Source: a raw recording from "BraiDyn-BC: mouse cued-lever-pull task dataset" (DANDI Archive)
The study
The collection links cortex-wide calcium activity to movement and behavioural change while 25 water-restricted, head-fixed mice learn, over 15 sessions, to pull a lever after a tone for water. The mice were also imaged at rest and, after training, under anaesthesia with sensory stimulation.

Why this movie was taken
It is an awake resting-state recording after training day 7, in a satiated female (VG1-GC#119, VGluT1-Cre::Ai162, 164 days old). No tones or rewards; the lever is free. GCaMP6s in excitatory neurons reports population calcium, not single cells, through the intact skull. Olfactory bulbs at top, visual cortex at bottom, left hemisphere on the left. Left panel: blue-excited fluorescence. Right panel: blue minus violet dF/F (brighter = more active), against each pixel's 25th percentile in the clip, -4.5% to +28.3%; some blood-flow signal may remain on vessels. 199 frames, 0-59.4 s, each averaging 9 raw frames (about 0.3 s), near the end of the session. Scale not recorded. Lever pulls: 0.2-2.0, 4.4, 6.0, 11.5, 16.7, 28.8, 30.2-32.6, 34.1, 35.2, 37.6, 38.9, 40.3-40.7, 48.2, 50.5-53.9, 55.2-57.9 s; lick contact 42.2 s. Load-sensor body movement was highest (over 3 times session average) at about 30-34, 36-38, 40-42, 52-54 and 56-58 s.

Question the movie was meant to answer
How is activity distributed across dorsal cortex at rest, and does it vary with spontaneous movement?

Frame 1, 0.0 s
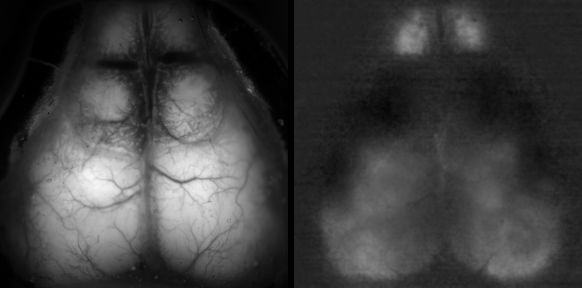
This is a mouse's dorsal cortex, with the olfactory bulbs in front, then frontal and motor areas, somatosensory cortex, and visual cortex at the back. VGluT1-expressing excitatory neurons carry GCaMP6s, so each region's signal reports summed calcium from cell bodies and neuropil, lagging spiking because the sensor decays over roughly a second. Callosal and thalamic connections normally keep the two hemispheres closely matched. In other awake mice, spontaneous movements and arousal raise activity across much of the cortex. With no tone or reward and a satiated animal, the recording asks how much of that fluctuation follows self-generated movement.

At this moment activity is uneven but largely bilateral. Both bulbs are the most active, perhaps driven by sniffing, which was not measured. Posterior and lateral visual areas and the central somatosensory–parietal territory are moderately raised, while frontal motor cortex sits at the low end of its range on both sides. A lever pull begins at about 0.2 s, within this averaging window, so the motor cortex may simply not have responded detectably yet. The thin streak on the midline follows the large draining vein and is probably residual blood-flow signal. The fluorescence panel's bright patches largely reflect expression, illumination and skull clarity, so they cannot be read as activity.

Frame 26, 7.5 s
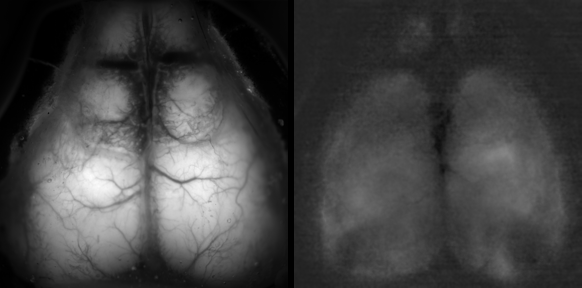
The excitatory network moves from a somatosensory burst, through a cortex-wide lull, into brief frontal bursts. During the first pull, bilateral somatosensory–parietal cortex rises to about 16% by 1.2 s, halves by 1.8 s, and partly returns at 2.4 s before fading. This could be limb and body feedback, or activity that began before the pull. Frontal motor cortex stays low throughout, so the sensor lag I suggested earlier does not explain its low signal.

By 3.6 s nearly all of dorsal cortex is quiet, probably because shared arousal or thalamic drive has dropped. Frontal cortex then acts on its own: a medial frontal rise at 4.2–4.5 s spans the 4.4 s pull, a stronger burst (about 10%) at 5.7 s comes just before the 6.0 s pull, and another at 6.9–7.2 s has no pull. Frontal bursts thus can precede a pull but do not need one. After the 6.0 s pull, a small right-sided focus appears where forelimb somatosensory cortex should lie. By 7.5 s both hemispheres are moderately active, so similar pulls do not recruit one fixed pattern.

The bulbs are at their lowest at 3.9–4.2 and 6.9 s, both during frontal activity, suggesting partly separate drive. The midline vessels' darkening around 5–7 s is probably residual blood-volume signal, not neuronal silence.

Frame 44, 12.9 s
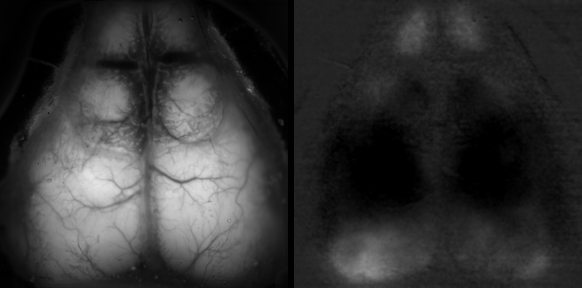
The excitatory network runs a series of frontal bursts that recruit the lateral margins and then somatosensory cortex, on both sides. Anterolateral frontal motor cortex is strongly active from 7.8 s while central cortex falls, and peaks at 9.6 s (about 15% left, 20% right) as lateral sensorimotor cortex joins. A second peak at 10.2 s fades by 11.1 s, leaving lateral somatosensory cortex active. No pull occurs between 6.0 and 11.5 s, so this sequence needs no lever movement. It may reflect unrecorded whisking or jaw movement, or an internally generated wave; successive recruitment alone does not prove spread through cortex.

Frontal cortex flares again at 11.4 s, in the same 0.3 s as the 11.5 s pull. Just afterwards the small right focus reappears in the same place, strengthening the forelimb-area reading. By 12.9 s central somatosensory–parietal cortex is very low while visual cortex is active, far more strongly on the left. Reduced drive is likely, though delayed blood-volume signal could deepen the trough. The bulbs weaken at 10.2–10.5 s and peak at 12.0–12.3 s as cortex quiets, again suggesting partly separate drive.

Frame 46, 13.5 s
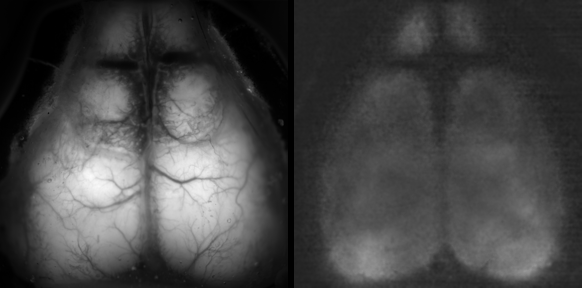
Excitatory cortex leaves its central lull and enters a broad, nearly even active state within about 0.6 s, on both sides. Frontal motor cortex and the lateral margins lead at 13.2 s, while a smaller somatosensory-parietal trough persists. By 13.5 s that trough has filled and frontal activity has faded. Visual cortex stays active throughout, and its right side catches up with the left.

The frontal-first order resembles the earlier sequence and again needs no lever pull, since none occurs between 11.5 and 16.7 s. Shared thalamic or arousal-related drive is a likely cause, perhaps with unrecorded facial movement.

Such a fast refill makes delayed blood volume, which I raised earlier, an unlikely main cause of the trough. The frontal fall from about 12 to 5% in 0.3 s is quick for GCaMP6s, whose half-decay in another transgenic line averaged about 0.4–0.65 s (PMC4177405). It appears in the uncorrected fluorescence too, and the brain image stays still, so frontal firing probably stopped abruptly. The bulbs' one-frame dip and return is too short to support separate drive.

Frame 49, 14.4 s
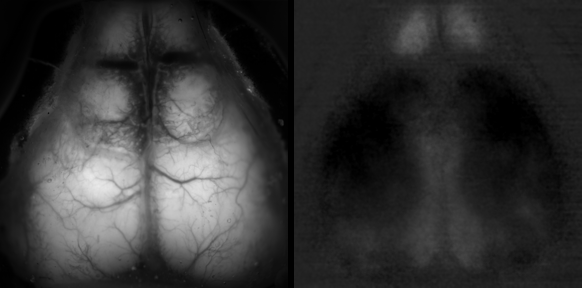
Excitatory cortex drops out of its broad active state in a front-to-back order, leaving the medial cortex as the most active cortical territory. Frontal motor and anterolateral areas fall first, on both sides, by 13.8 s, while somatosensory-parietal cortex is briefly raised, including the right forelimb-area focus and a more lateral right patch. These posterior areas then fade by 14.1 s, and at 14.4 s the trough is deepest in anterolateral sensorimotor cortex. A paired medial band, probably retrosplenial cortex reaching forward toward medial motor cortex, holds up or rises slightly. It is wider than the midline vein, so vascular signal alone is unlikely.

In other mouse recordings, medial and lateral sensorimotor networks often fluctuate in opposition, and a similar switch in shared drive is plausible here, without a lever pull. The frontal decline continues over several frames and is too large for the trace of image shift at 13.8 s to produce, so it is probably real deactivation. The bulbs stay raised as cortex quiets, renewing the case for partly separate drive.

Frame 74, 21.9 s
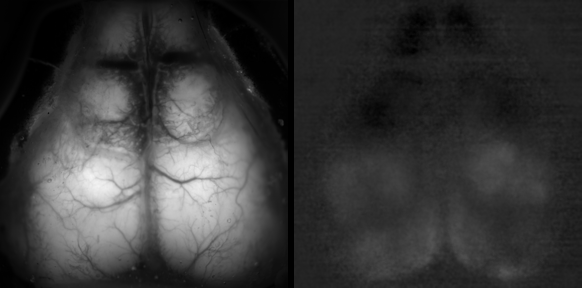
Excitatory cortex alternates between two bilateral patterns, and frontal cortex fires in repeated short bursts. At 15.0 and 15.6 s anterolateral frontal and retrosplenial cortex are active around a central trough, but retrosplenial cortex peaks between them, at 15.3 s, when frontal cortex has dimmed. Joint activity makes my medial-versus-lateral description at 14.4 s too simple, yet the two areas do not rise as one unit. By 16.8 s somatosensory cortex is raised and frontal cortex low; at 17.4 s a frontal–lateral burst follows, and by 18.0 s frontal, retrosplenial and visual areas are active around deep paired troughs.

Further frontal bursts at 19.2 and 20.1 s (8–10%) flank a nearly even state. Activity then shifts to medial frontal motor cortex and right visual cortex at 20.7 s, and to somatosensory cortex, slightly stronger on the right, by 21.6–21.9 s. Body movement is low from 18 s, so shared thalamic or neuromodulatory drive probably shapes these switches, though delayed blood volume could deepen the 18.0 s trough.

The right forelimb-area focus is bright by 16.5 s, before the 16.7 s pull, and returns at 21.9 s without one. It is not pull-specific. The bulbs often oppose frontal cortex, yet both are low at 21.9 s, so the coupling is loose.

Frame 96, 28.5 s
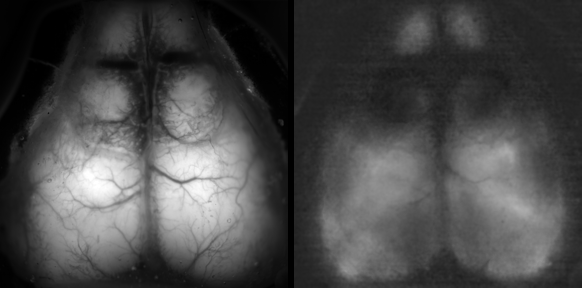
The excitatory network keeps switching regional patterns without a lever pull, then enters a strong posterior burst just before one. From 24.0 s somatosensory cortex becomes active on both sides, at first with visual cortex low, and reaches about 11% at 24.6 s as visual cortex joins. By 25.2 s frontal cortex has dropped and a right lateral somatosensory area stands out, probably whisker cortex receiving left-sided input. Cortex falls to a near-lull at 25.8–26.1 s. Anterolateral frontal cortex then bursts at 27.0 s with retrosplenial cortex moderately raised, a looser repeat of their earlier pairing, and again at 27.6 s. The small right forelimb-area focus fades in the lull but returns from 26.4 s, again without being tied to a pull.

By 28.5 s somatosensory–parietal and lateral visual cortex are strongly active on both sides and frontal cortex is low, much as at 1.2 s. The pull is logged at 28.8 s and GCaMP6s lags spiking, so feedback from that pull is unlikely to start this burst. Rising arousal or earlier unlogged movement is more plausible. The bulbs are high at 25.2 and 28.5 s, when frontal cortex is low, but now rise alongside posterior cortex rather than as cortex quiets.

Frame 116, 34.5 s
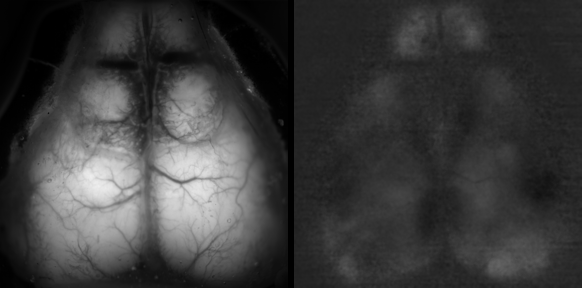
Somatosensory–parietal cortex enters the strongest bilateral burst so far, sustained through the long pull. Central areas already reach 24% at 29.1 s, after the brief 28.8 s pull but before the 30.2 s one, so feedback from the longer pull cannot start the burst. Limb and body feedback, with arousal, probably sustains it through 32.4 s. Anterolateral frontal cortex flares sharply on both sides at 30.0 s (about 17%), in the same 0.3 s as the long pull's onset, and is back near baseline by 31.2 s. This could be a movement-initiating signal, though similar bursts occurred without pulls.

The left side broadens, and its forelimb area, until now usually weaker than the right, becomes its equal or slightly stronger. That fits contralateral input from the right forelimb, the limb trained on this lever, although the limb used here was not recorded. A medial frontal strip outlasts the anterolateral flare, so frontal cortex does not act as one unit. The sharp midline signal is probably blood-flow residue; the paired activation does not follow vessels.

The burst has largely collapsed by 33.6 s, after the pull ends at 32.6 s. Movement averaged over 32–34 s is still high, but cannot be timed more finely. The 34.1 s pull does not visibly rekindle it; visual cortex and the bulbs retain modest activity. A pull alone therefore does not guarantee strong recruitment.

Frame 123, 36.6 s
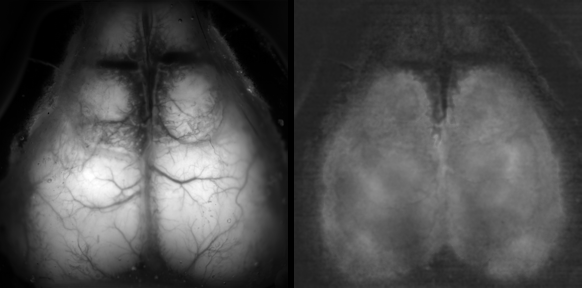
Excitatory cortex repeats its frontal-first pattern, falls into a brief lull, then switches on almost everywhere as vigorous movement resumes. At 34.8 s anterolateral frontal motor cortex rises sharply on both sides, extending along the lateral margins, while visual cortex and the bulbs fall. Logged lick contact is absent, so licking is an unsupported explanation; jaw or whisker movement remains possible. By 35.1 s the frontal burst is fading and visual cortex is deeply low. The right forelimb-area focus returns faintly at 35.4 s, shortly after the 35.2 s pull, but most of cortex is quiet by 36.0 s.

Weak frontal, medial and visual recovery at 36.3 s becomes a cortex-wide rise by 36.6 s. It falls in the high-movement window from 36 s and precedes the 37.6 s pull, so shared arousal and body-movement signals are likelier than pull feedback. Central cortex brightens by about 12% in the uncorrected fluorescence as well, and the image barely shifts, so this sudden jump is mostly real activity. The bulbs do not yet join it.

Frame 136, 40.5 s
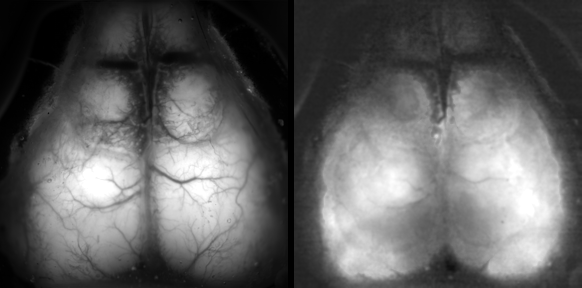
Excitatory cortex produces two posterior bursts within one long stretch of vigorous movement, separated by a brief dip. By 37.2 s somatosensory–parietal and visual cortex are strongly active on both sides, extending the 36.6 s jump. This starts before the 37.6 s pull, and frontal cortex has dropped by 37.8 s. Central activity halves every 0.3 s or so to about 5% at 38.7 s, near the fast limit for GCaMP6s decay, so residual blood-volume signal may deepen the dip. Movement averaged over 38–40 s remains nearly three times normal, so the dip does not mark a clear pause in movement.

Around the 38.9 s pull, somatosensory and visual areas recover gradually while lateral sensorimotor cortex stays low. Between 39.9 and 40.5 s those lateral areas switch on abruptly, most strongly in right lateral somatosensory cortex, probably including whisker cortex, with right frontal cortex also above left. The posterior rise precedes the 40.3 s pull, so arousal or whole-body movement is a likelier trigger than pull feedback, which may add later. Retrosplenial cortex is recruited less.

The bulbs rise with the posterior pattern but drop at 40.2–40.5 s as lateral and frontal areas join.

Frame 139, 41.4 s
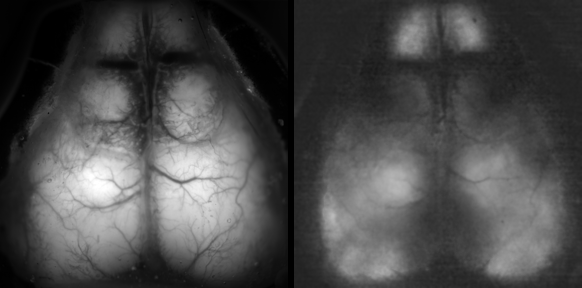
The posterior burst is winding down after the 40.7 s pull ends, perhaps because arousal drive or limb input has dropped. Body movement is high on average over 40–42 s, but that two-second mean cannot show whether movement outlasts the burst. The decline is uneven: right lateral somatosensory cortex, so strong at 40.5 s, falls to half by 41.1 s, and by 41.4 s frontal and anterolateral sensorimotor areas are low on both sides. Central somatosensory, visual and left lateral cortex keep moderate activity, with central areas still at 14–18%, so these areas either receive input longer or had more calcium left to clear. Retrosplenial cortex fades to a weak paired band between them, again not following the central areas.

The bulbs jump back by 40.8 s, while cortex is still strongly active, then stay high as it fades. Their fall at 40.2–40.5 s was thus brief and is weak evidence of opposition to cortex. Their later signal favours either partly separate drive, possibly sniffing, or a response that trails cortex.

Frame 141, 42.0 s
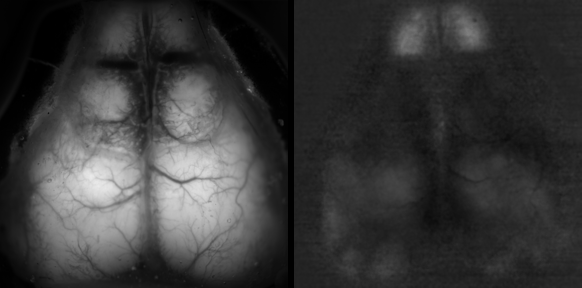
Excitatory cortex finishes leaving the posterior burst and reaches another near-lull just as the vigorous movement bout ends at about 42 s. Frontal and anterolateral areas are already at their lowest by 41.7 s. Somatosensory–parietal, visual and left lateral cortex fade together, leaving only faint patches in the same places by 42.0 s. This uniform fading fits residual calcium clearing after drive has dropped better than the longer-lasting input I also suggested at 41.4 s. Central cortex dims in the uncorrected fluorescence too, so subtraction alone does not produce the fall. Still, losing most of the signal in 0.6 s is fast for GCaMP6s, and delayed blood volume after the burst probably deepens it. The narrow midline signal that rises as cortex falls is probably vascular.

The bulbs fall by only about a third while central cortex loses most of its signal, so they either have partly separate drive or trail cortex. Frontal and lateral cortex show no clear preparatory rise before the 42.2 s lick contact.

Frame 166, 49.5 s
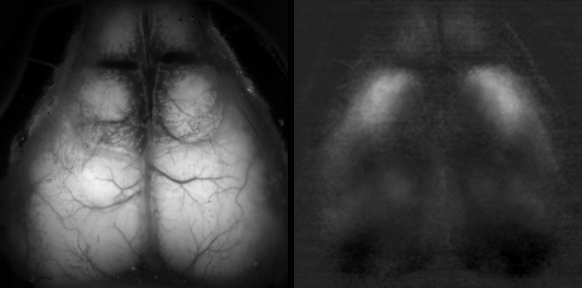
Excitatory cortex keeps changing state through a stretch without the highest logged movement, so vigorous movement is not required for these switches. The 42.2 s lick contact is followed by near-quiet cortex at 43.2 s. Frontal motor cortex is then broadly active on both sides at 44.4 s while the bulbs are deeply low. Somatosensory cortex follows, reaching 8–10% at 45.0 s without a pull, and fades to small paired central foci by 45.6 s as the bulbs peak. These foci lie behind and medial to the right forelimb-area focus, where hindlimb and trunk cortex is expected, so they are not its left partner.

By 47.1 s somatosensory–parietal cortex falls into its deep trough while anterolateral frontal cortex is modestly raised. No strong posterior burst is seen just beforehand, so withdrawn drive is likelier than delayed blood volume. Frontal cortex bursts at 48.0 s, in the same 0.3 s as the 48.2 s pull, and activity is nearly even by 48.3 s, too early for feedback alone.

Anterolateral frontal cortex peaks at 49.2 s (about 17%), without a pull, and stays strongly active at 49.5 s with visual cortex low. Retrosplenial cortex is only weakly raised, so its earlier pairing is not obligatory. Shared drive, or unrecorded facial movement, could produce this pattern.

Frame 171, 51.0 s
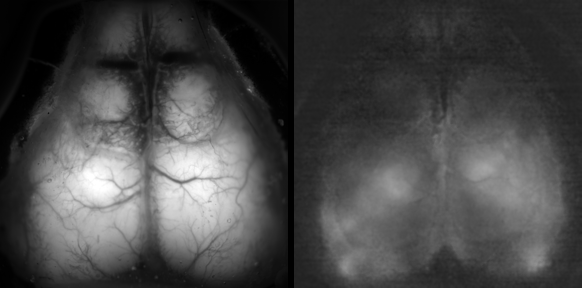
Excitatory cortex switches from its frontal pattern to a posterior one as a long lever pull begins. Anterolateral frontal activity fades on both sides by 50.1 s, then flares again at 50.4 s while visual cortex stays deeply low. This flare coincides with the pull's start at 50.5 s, as frontal flares did with the 30.2 and 48.2 s pulls, so it could include a motor signal. The stronger burst at 49.2 s had no pull, which argues against a pull-specific command.

By 50.7 s activity spreads across nearly all cortex, and by 51.0 s somatosensory–parietal cortex and paired posterolateral visual areas dominate while frontal cortex is low. Limb feedback is plausible here because the rise follows pull onset, though arousal could drive both. Central cortex also brightens in the uncorrected fluorescence, supporting real activity.

The paired central foci strengthen together, in the probable hindlimb and trunk area, so the response is not confined to the forelimb that works the lever. The bulbs, weakly raised at 50.1 s, drop during the frontal flare, again in loose opposition.

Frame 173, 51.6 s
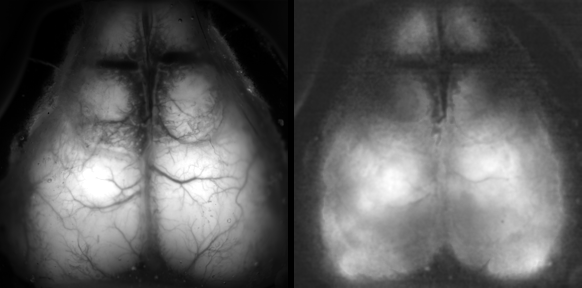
The posterior burst builds rapidly as the pull continues, in a bilateral pattern closely resembling that of the other long pull, around 31.5 s. The paired central foci strengthen and spread into their surroundings, lateral sensorimotor cortex joins by 51.3 s, and by 51.6 s somatosensory–parietal and posterolateral visual cortex are strongly active. The left central territory is again broader, which would fit input from the right forelimb, the limb trained on this lever, though limb use was not recorded here. A medial frontal strip also joins on both sides while anterolateral frontal cortex stays low. Retrosplenial cortex rises at the same time but much less.

Central growth is visible from 50.7 s, within about 0.3 s of pull onset, and continues for another second. Sustained limb feedback and rising arousal are both plausible, with GCaMP6s summing ongoing spiking. Central cortex brightens in the uncorrected fluorescence too, supporting real activity; the midline flash at 51.3 s is probably blood-flow residue.

The bulbs rise sharply with posterior cortex, as at 28.5 s, so they do not simply oppose cortex; arousal-linked sniffing is possible.

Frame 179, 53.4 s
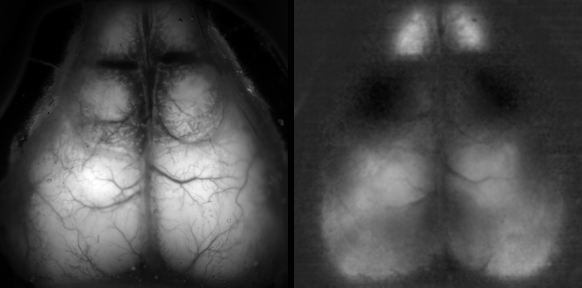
Somatosensory–parietal cortex reaches its peak at about 51.9 s, strongest on the left, and then winds down on both sides, although the pull lasts until 53.9 s and vigorous movement is logged until about 54 s. The end of a pull is therefore not needed for the burst to fade, weakening the explanation I offered at 41.4 s. Adapting sensory responses or falling arousal drive is more plausible. The decline over about 1.5 s fits GCaMP6s clearance with reduced, perhaps continuing, spiking better than the faster collapses at 38 and 42 s did, and central cortex dims in the uncorrected fluorescence too.

Anterolateral frontal cortex sinks into a deep paired trough, and the medial frontal strip largely fades by 53.4 s, so neither sustains activity through the pull. Delayed blood volume after the 50.4 s frontal flare may deepen that trough; darkening midline vessels at 53.4 s suggest a vascular contribution.

The bulbs keep rising to about 52.8 s and remain high as cortex fades, again favouring partly separate drive, possibly sniffing.

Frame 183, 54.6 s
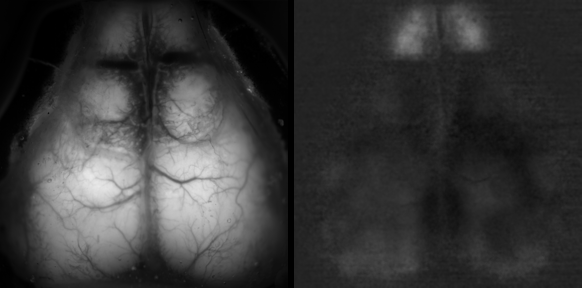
Excitatory cortex completes its exit from the long-pull burst and reaches a near-lull. Somatosensory–parietal and visual areas fade on both sides, still moderately active at 54.0 s and nearly empty by 54.6 s. The decline began during the pull, but its last phase follows the end of both the pull (53.9 s) and vigorous movement (about 54 s), so losing the remaining limb and arousal drive probably finishes it. Left central cortex also dims in the uncorrected fluorescence, supporting a real fall in calcium.

As posterior cortex empties, the paired anterolateral frontal trough fills back to near its surroundings. This could be released suppression or recovering blood volume; it is not a new frontal burst. Retrosplenial cortex instead becomes the deepest paired trough, as after the burst at 41.4 s, with a vascular contribution possible so close to the midline vein.

The bulbs dip by 54.0 s but rebound and stay active while cortex is quiet, again favouring partly separate drive.

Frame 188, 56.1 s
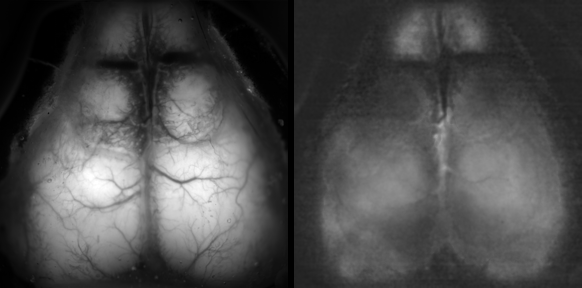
Excitatory cortex repeats, more weakly, the frontal-to-posterior sequence seen around the previous long pull. At 54.9 s anterolateral frontal cortex rises modestly on both sides (3–4%) while the rest of cortex sinks, and visual cortex is still deeply low at 55.2 s, when the pull begins. The refilling I called not a new burst at 54.6 s may therefore have been the start of this frontal phase. Its lead of about 0.3 s would fit movement preparation, but stronger frontal activity has occurred without pulls.

By 55.5 s activity is broad; somatosensory–parietal cortex dominates by 55.8 s and strengthens with lateral and visual areas by 56.1 s, while retrosplenial cortex rises less. Limb feedback and rising arousal are both plausible, since this growth follows pull onset. Body movement is logged only as two-second means, so its own start near 56 s cannot be placed after the cortical rise. Central cortex brightens in uncorrected fluorescence too; the midline vessel flash is probably blood-flow residue.

The bulbs drop during the frontal phase and recover with posterior cortex, strengthening their loose opposition to frontal cortex, although the 0.3 s drop is too fast for calcium clearance alone.

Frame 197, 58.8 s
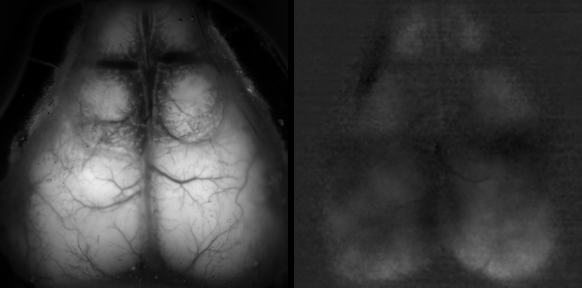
Excitatory cortex completes its third long-pull burst and again ends near a lull. Activity broadens at 56.4–56.7 s to lateral sensorimotor and frontal cortex, both somewhat stronger on the right. Somatosensory–parietal and lateral visual areas peak at about 56.7 s, near 20%, while retrosplenial cortex stays low. Frontal and lateral activity retreats by 57.6 s, before the pull ends at 57.9 s, again suggesting adaptation or falling arousal rather than pull release alone.

Most of the collapse comes between 57.9 and 58.8 s, after the pull has ended, when limb drive probably drops. Body movement from 58 s averages about twice normal, lower than during the pull but not absent. Central cortex dims clearly in the uncorrected fluorescence, supporting a real calcium fall, though blood volume may deepen it. Visual cortex keeps weak activity, stronger on the right, and the anterolateral frontal trough partly refills.

The bulbs drop briefly as the burst broadens, peak as it fades, then fall with cortex by 58.8 s. Their drive is therefore only partly separate, perhaps sharing arousal or movement-linked sniffing.

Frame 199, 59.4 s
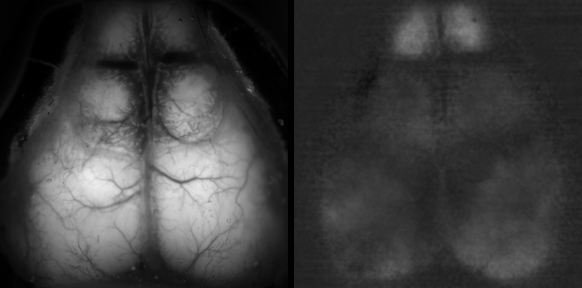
Excitatory cortex stays near its lull while the olfactory bulbs reactivate. Both bulbs climb steadily from 58.8 to 59.4 s and end as the most active territory. No pull is logged, but body movement still averages about twice normal, so movement-linked sniffing is possible. Their low signal at 58.8 s was therefore a brief dip.

Anterolateral frontal cortex changes little, staying at 1–3%, so the bulbs' rise is not matched by a frontal fall here. The dark lateral sensorimotor trough partly fills, more clearly on the right, by recovering blood volume or weak renewed input. Visual cortex dims slightly but stays stronger on the right, and a small left lateral somatosensory focus persists.

Across the clip, somatosensory–parietal, visual and bulb signals follow body movement closely: compared in two-second steps, each correlates with it at about 0.9. Anterolateral frontal cortex does not (about -0.1); half of its bursts fall more than a second from any pull. Movement thus strongly shapes how active posterior cortex is, while frontal bursts and weaker posterior switching run on without logged pulls or high movement; unrecorded facial movement remains possible.

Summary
Dorsal cortex works here as a bilateral network of excitatory neurons that switches between regional patterns within seconds, probably through callosal connections and shared thalamic or arousal drive; matched left and right regions correlate at 0.90–0.99. GCaMP6s reports each area's summed calcium, smoothed by slow decay. In one pattern, anterolateral frontal cortex fires in short bursts, about 22 in the minute (strongest at 9.6, 30.0 and 49.2 s), occasionally with retrosplenial cortex (15.0, 27.0 s). In the other, somatosensory–parietal and usually visual cortex dominate while anterolateral frontal cortex stays low (1.2, 28.5, 41.4 s). Near-lulls separate many episodes (3.6, 25.8, 42.3, 54.9 s).

The strongest posterior bursts came during long pulls, around 29–32, 51–53 and 55.5–58 s, with further bursts during vigorous movement near 37.5 and 40.5 s. Limb feedback and arousal probably sustain them, but several began before the nearest pull or faded before it ended. A small right forelimb-area focus recurred, but was not tied to pulls. The olfactory bulbs mostly rose with posterior cortex, trailing it slightly, with some activity of their own (12, 59.4 s). Residual blood-volume signal probably deepened some troughs.

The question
The movie answers this largely, for one minute of one mouse. Resting activity is bilateral and organised into alternating frontal and posterior patterns, not evenly spread. In two-second steps, somatosensory–parietal and visual activity follow body movement closely (correlation about 0.9), averaging about 17% in central cortex when movement is high and 1% when it is below the session average. Anterolateral frontal activity does not (-0.1). Two other resting mice in the collection gave 0.87 and 0.84 for central cortex and no positive frontal link. Single pulls predict less: the 4.4 and 34.1 s pulls were followed by little response, and weaker switching continued without pulls (12.9–15.6, 18–27 s). Two-second movement averages, slow calcium decay, imperfect blood correction and unmeasured facial movement prevent separating movement signals from arousal.

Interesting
1. Frontal flares fell in the same 0.3 s as pull onset at 11.5, 30.2, 48.2 and 50.5 s, and just before the 6.0 s pull, often followed by posterior activity. This could reflect preparation or a general state transition. Frontal signal at pull onsets was above that at time-shifted moments, but half the bursts had no pull within a second, so preparation is doubtful. Brief, symmetric anterolateral events can also be epileptiform in some GCaMP6 lines (PMC5604087), a source these 0.3 s averages cannot exclude. Full-rate traces, cortical field potentials and pull-aligned face video would test these.

2. The bulbs followed posterior cortex (correlation 0.75, best at a lag of about 0.3 s) and body movement, yet dipped during several frontal bursts and stayed high briefly as posterior cortex faded (52.8–54.6 s). Movement-linked sniffing is a plausible shared drive. I am confident of the coupling, but not of its cause. Recording respiration and blocking the nostrils would test it.

3. Somatosensory bursts faded while long pulls were still held (51.9–53.4, 56.7–57.6 s), and retrosplenial cortex was low after two bursts (42.3, 54.9 s). Adaptation, falling arousal or delayed blood volume could explain this. I am moderately confident of the fading and less so of the retrosplenial trough. Pupil tracking, imposed limb movement and GFP-control mice would distinguish them.

